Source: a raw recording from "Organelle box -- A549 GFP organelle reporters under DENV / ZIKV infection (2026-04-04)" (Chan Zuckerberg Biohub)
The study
Live A549 human lung adenocarcinoma cells, each well carrying one GFP-tagged organelle marker, were imaged in 3D every 6 h on a spinning-disk confocal. Wells were uninfected, Dengue-virus-infected or Zika-virus-infected, one well each for this marker, with nine fields per well.

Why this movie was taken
It is one uninfected control field (well D1) in a systematic collection, not chosen for what it shows, and may be uneventful. Left panel: GFP-tagged EDC4, a P-body marker, as a maximum projection that may not span the cells' whole depth. Right panel: label-free phase of the same field, one plane, reconstructed from brightfield. There are five frames, at 0, 6, 12, 18 and 24 h after the first; cells can move, divide or detach unseen between them. Scale 0.352 µm per pixel. Fluorescence is reduced in size and shown at gamma 0.7 with contrast fixed across this marker's movies; the brightest parts can saturate. Bleaching, drift and focus are uncorrected. No virus was added to this well. Predicted nucleus and membrane channels are not shown. Fields of one well may overlap and are not independent replicates.

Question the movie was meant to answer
Without infection, how are the EDC4-GFP signal and the cells' number, shape and arrangement distributed, and do they change over 24 h?

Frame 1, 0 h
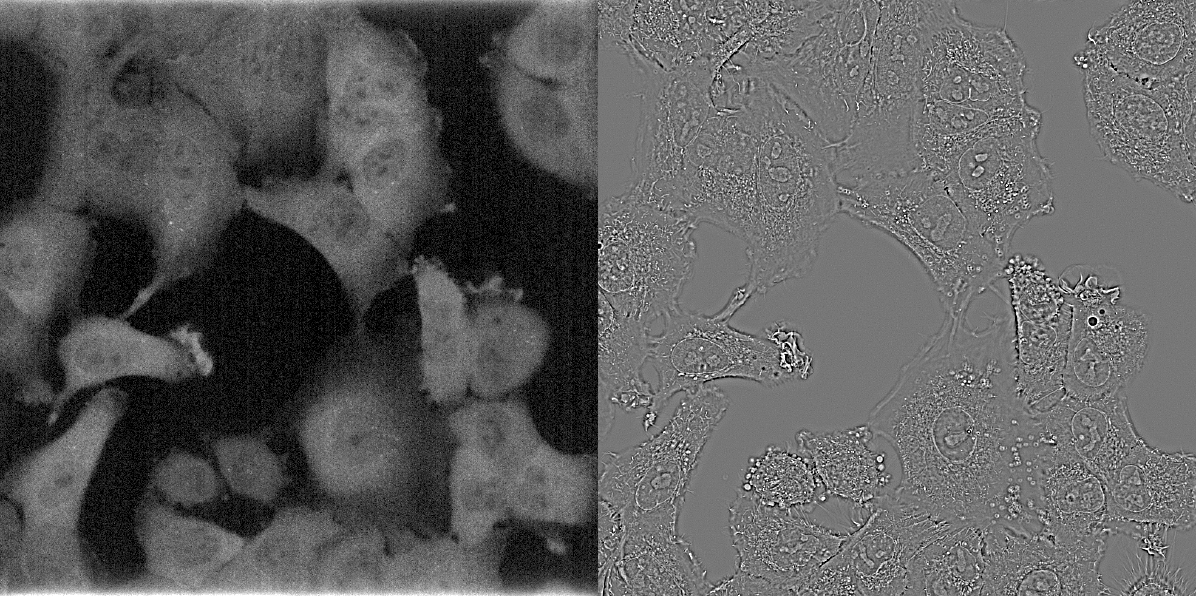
EDC4 is a cytoplasmic scaffold thought to recruit the decapping enzyme DCP2 and its regulators, including DCP1, and to help pass uncapped mRNA to the exonuclease XRN1 [PMC13103063]. Part of it concentrates in P-bodies, condensates of repressed mRNA and decay factors, while the rest stays dispersed. In other work, flaviviruses disturb P-bodies and their RNA stalls XRN1; this uninfected well shows how the protein and the cells behave without that challenge.

At the start, most detectable EDC4-GFP is dispersed: haze fills the cytoplasm, nuclei are only modestly dimmer, with darker spots matching the nucleoli seen in phase. Only a few small puncta stand out, such as those in the cell above the gap, and these are candidate P-bodies. The weak signal and reduced image size could hide smaller ones, so sparse puncta do not prove few P-bodies.

The A549 cells form spread, touching islands around open substrate. One cell beside the central gap is polarised, with a ruffled front facing the gap and a thin tail behind, as if migrating into it. Its bright ruffle probably reflects folded, thick cytoplasm rather than EDC4 recruitment. Below the gap, two small, compact, granular neighbours, already dimmer in EDC4-GFP than the cells around them, could be recent daughters or poorly attached, stressed cells; one frame cannot decide.

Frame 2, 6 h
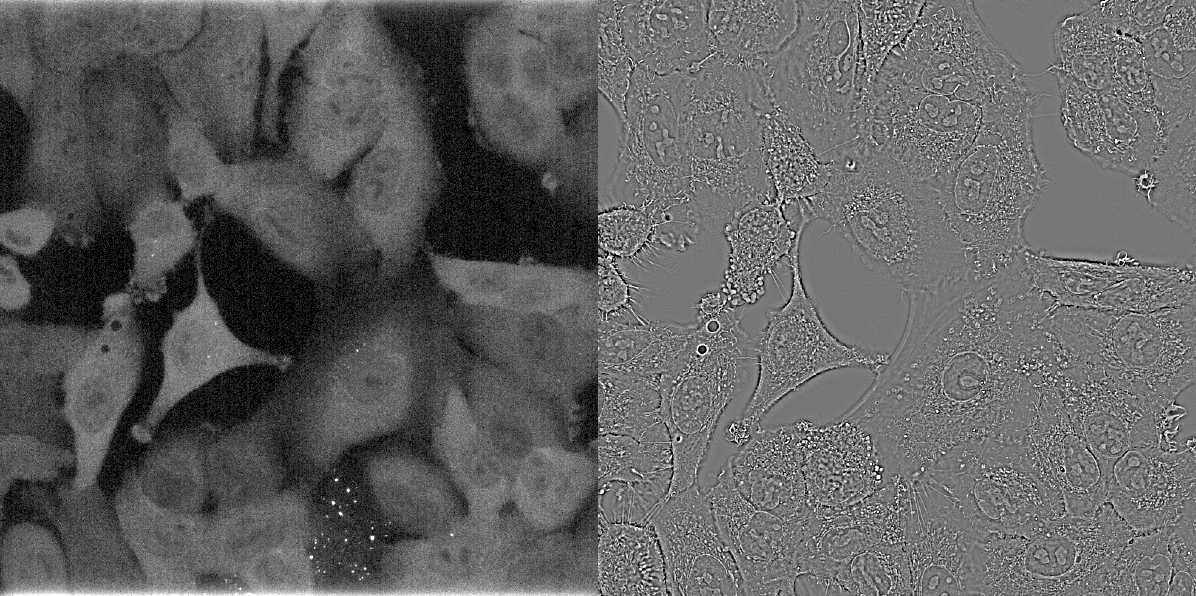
The A549 cells remain motile and are closing the central gap. The large flat cell bordering it, which at 0 h met the island above only through a narrow tip, now abuts it along a broad front, while a three-armed cell stretches across the remaining opening. It may be the earlier polarised cell, but six unseen hours prevent certain matching. The two compact cells below have probably flattened against their neighbours, which weakens the poor-attachment or stress reading. Two bright, rounded cells now lie one above the other at the field's left margin, held by radial fibres. They are probably new daughters, so division is adding cells while others migrate.

EDC4-GFP stays mostly dispersed, with a few puncta in the three-armed cell and its upper neighbour as candidate P-bodies. The exception is a region below the large cell where phase shows thin cell material but the haze is well under half its neighbours' and many bright puncta appear; a second such patch just enters the field's lower margin. EDC4 condensing into P-bodies could explain both features. More probably, cells with little or no tag have moved in carrying autofluorescent vesicles such as lysosomes: other fields of this well already held haze-poor, punctate cells at 0 h, so this looks like a standing minority rather than a new response.

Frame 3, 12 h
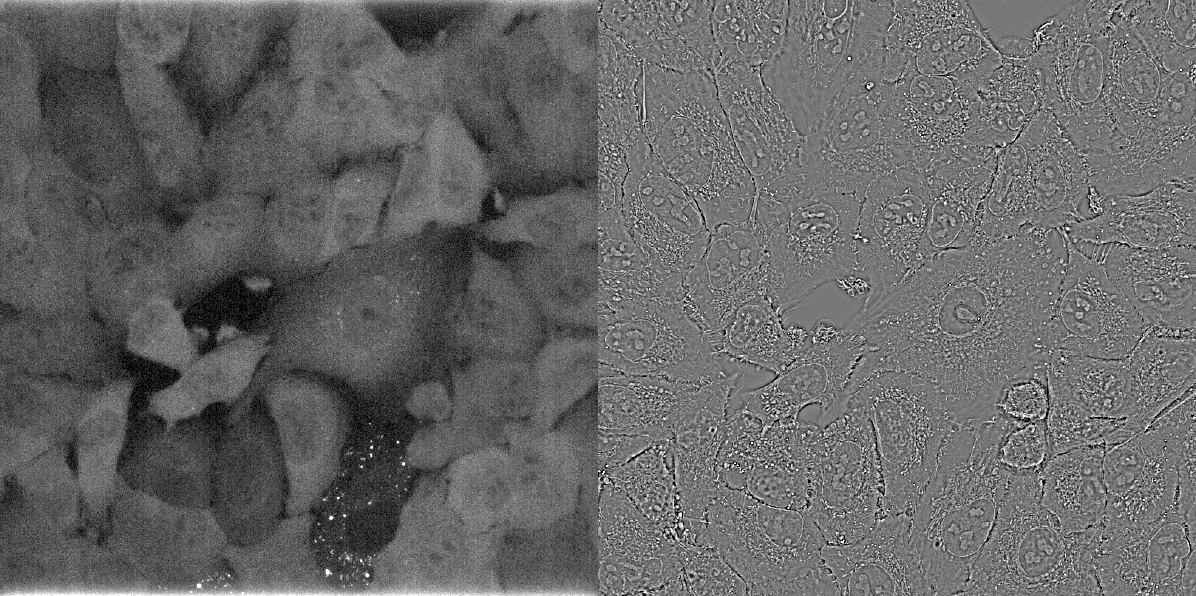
The A549 cells have nearly completed a continuous sheet: the central opening has shrunk to small pockets, and cells now occupy most of the bare substrate to the upper right. Migration and spreading clearly contribute. Division probably does too, since two small, rounded cells now sit side by side below the large flat cell, like recent daughters, although no mitosis was caught. The probable three-armed cell has lost its long processes and lies compactly among its neighbours, as expected when free space disappears.

EDC4-GFP remains mainly dispersed. The large flat cell now shows several small puncta around its nucleus, rather than one or two. These may be P-bodies, but focus or cell thickness could change the count. The haze-poor region is now clearly a cell: phase shows its nucleus, and its bright puncta persist among normally hazy neighbours. This stable contrast favours a low-tag cell with autofluorescent lysosomes, without excluding EDC4 condensation.

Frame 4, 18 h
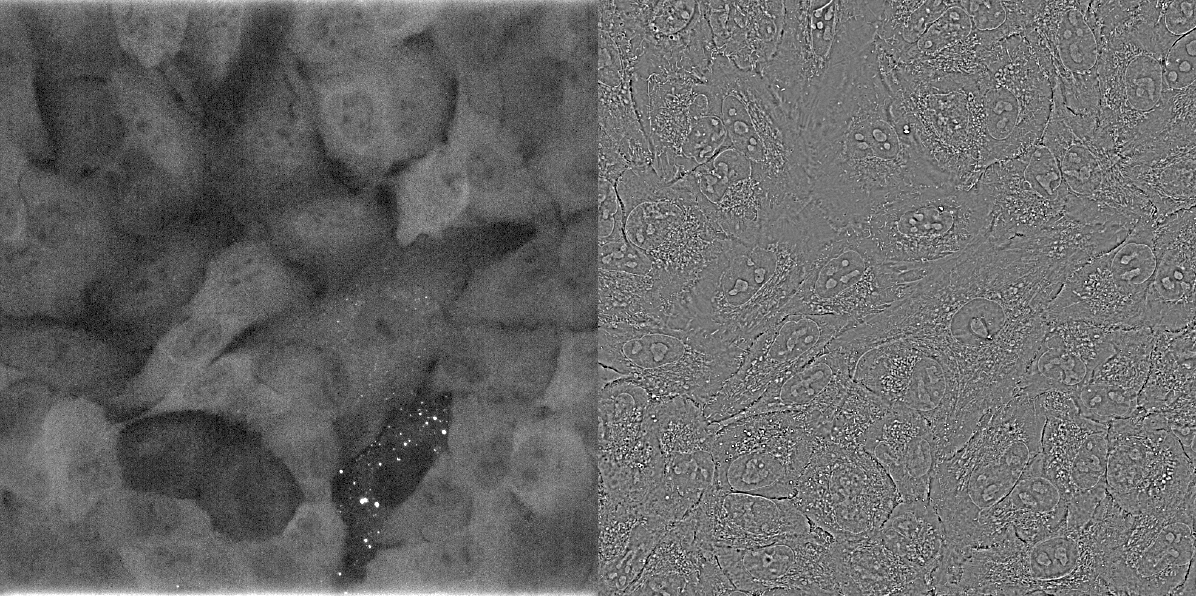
The A549 cells have now closed the sheet: the 12 h pockets are gone, and the brighter cells that bordered them have stretched into an oblique, touching group across the former gap. Spreading and rearrangement probably did this, since neighbours now limit each other and little free edge remains. The rounded pair is no longer visible, and flattened cells occupy that area, which fits daughters respreading after division, though not tracked directly.

EDC4-GFP is still mainly dispersed. Dim areas between cell bodies contain thin, fibrous lamellae in phase, so their low signal probably reflects thin cytoplasm rather than lost EDC4. The large flat cell, recognisable by its single big nucleolus, has at least as many fine perinuclear puncta as at 12 h, while other hazy cells show almost none; this strengthens the case for real structures, possibly P-bodies. Below the former gap lies a dim, flat pair without bright puncta, probably the compact pair of 0 h. It was only mildly dim then and darkened as it spread, so thin cytoplasm adds to any low tag level the two share. The haze-poor cell has shifted and elongated, and some of its puncta form larger, clumped spots; lysosomes or condensates could both cluster or fuse, so their identity stays open.

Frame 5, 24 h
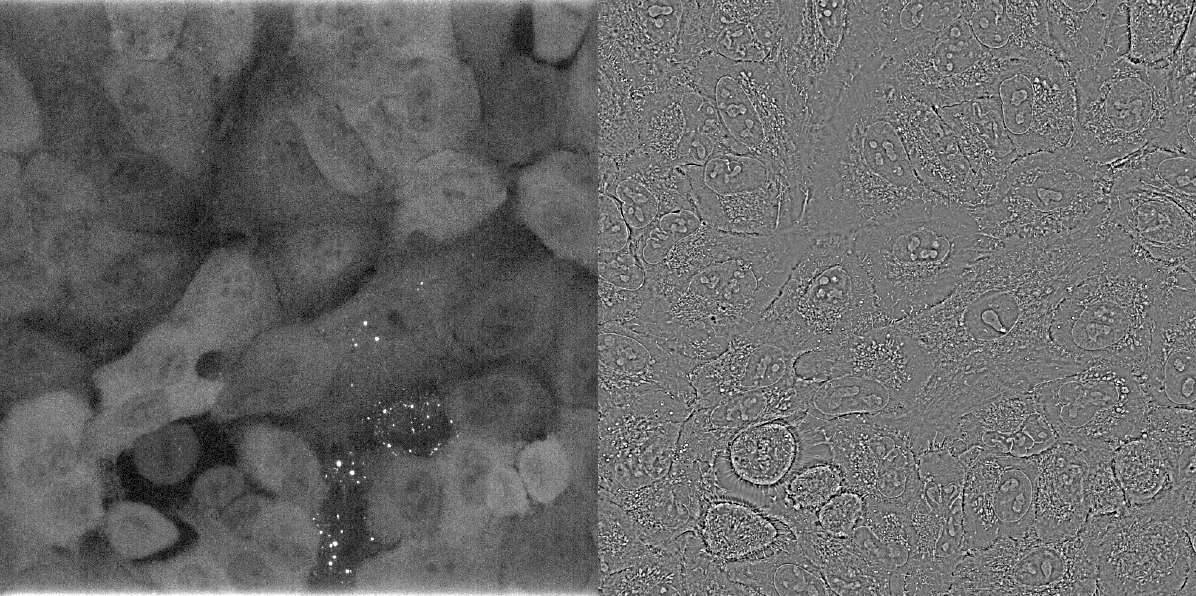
The A549 sheet is still proliferating, and division has probably reopened part of it. Where the dim, flat pair lay, one similarly dim cell is now spherical and two smaller dim cells sit side by side. One sister probably divided while the other entered mitosis: in the round cell, phase shows no nuclear outline, and a dark band across the EDC4-GFP coincides with a granular column in phase, as expected of a metaphase plate excluding the protein. These cells stay dimmer than other rounded cells here, so thinness alone no longer explains the low signal, which fits an inherited low tag level. As cells rounded, they pulled away from neighbours, leaving bare substrate crossed by fine, probably retraction, fibres. The angular, compact cell below is brighter and so probably unrelated; it may be rounding or stressed. Another small, rounded pair to the right could be new daughters.

EDC4-GFP stays mainly dispersed. In the large flat cell, a few brighter spots replace most fine puncta. P-body fusion or growth could explain this, but their brightness now falls in the haze-poor cell's range, so vesicles from that neighbour, or a thin process of it lying over the cell, are at least as plausible. The haze-poor cell itself has probably divided unseen: two separate haze-poor bodies, each with puncta and apparently its own compact nucleus, replace the single-nucleus cell. Low haze and puncta therefore seem to pass to both daughters, although what the puncta are remains unresolved.

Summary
EDC4 is a scaffold of the mRNA-decapping machinery, present both dispersed in the cytoplasm and in P-bodies, where repressed mRNA and decay factors concentrate. In these uninfected A549 cells, most visible EDC4-GFP stayed dispersed from 0 to 24 h, with only sparse small puncta as candidate P-bodies. The cells themselves changed more. At 0 h they formed islands around open substrate, including one polarised, ruffled cell. By 6 h a large flat cell and a three-armed cell spanned much of the central gap. By 12 h only small pockets remained, and by 18 h a continuous sheet had formed, through spreading, rearrangement and probably division. At 24 h a spherical cell and small paired cells occupied the area of an earlier dim, flat pair, beside newly bared substrate. A band excluding EDC4-GFP in the spherical cell, matched in phase, indicates probable metaphase, with recent division beside it. From 6 h, a region with well under half its neighbours' haze carried bright puncta; by 12 h it was clearly a cell. By 24 h it had probably divided into two haze-poor, punctate bodies. What the puncta are is unresolved.

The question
Partly answered. Without virus, EDC4-GFP is mainly dispersed through the cytoplasm, weaker in most nuclei, and variable between cells; all five frames show this. The typical haze level stayed steady and there was no field-wide shift into puncta. The bright puncta at 6–24 h are confined mainly to the haze-poor cell or its descendants, with some spots in the large flat neighbour at 24 h. Similar cells are present at 0 h in other fields of this well, so they are not a response arising during filming. Cell arrangement clearly changed from separated islands (0 h) to a closed sheet (18 h), with local reopening at 24 h, and cells became more crowded and polygonal. Visible cells rose from roughly 30 to roughly 50 by eye, but entry into the field, missed divisions and six-hour gaps prevent a growth rate. Weak signal, bleaching and focus prevent firm P-body counts or intensity trends.

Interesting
1. The haze-poor cell keeps bright puncta for 18 h, and both bodies that replace it carry them. Two other fields of the well, which may overlap with this one or each other, hold such cells from the start. In one, two punctate bodies also replaced one. This favours a stable, inherited state: cells without the tag, carrying autofluorescent vesicles such as lysosomes. EDC4 condensation is the alternative. Staining for EDC4, DCP1A and LAMP1, imaging off-channel autofluorescence, and cycloheximide, which usually dissolves P-bodies, would separate these.

2. The large flat cell can be followed through all five frames by its single big nucleolus, with no seen division while its neighbours probably divide. Its nucleus, about 16–19 µm across, is not clearly larger than others nearby. It could be senescent, polyploid or just slow-cycling; confidence is low. DNA content, p21 and β-galactosidase staining with 10-minute imaging would test this. Its fine puncta become more frequent by 12–18 h, then give way to a few much brighter spots at 24 h. Faster 3D imaging could separate fusion from vesicles arriving or lying over it.

3. A compact, mildly dim pair at 0 h probably becomes the dim, flat pair of 18 h and then a dim rounded cell and small pair at 24 h. Spreading explains part of the dimness, but these cells stay dimmer than other rounded cells, so tag level may be inherited through division; confidence is moderate. Lineage tracking and comparing GFP between sisters and unrelated cells, with a DNA marker to confirm mitosis, would test it.

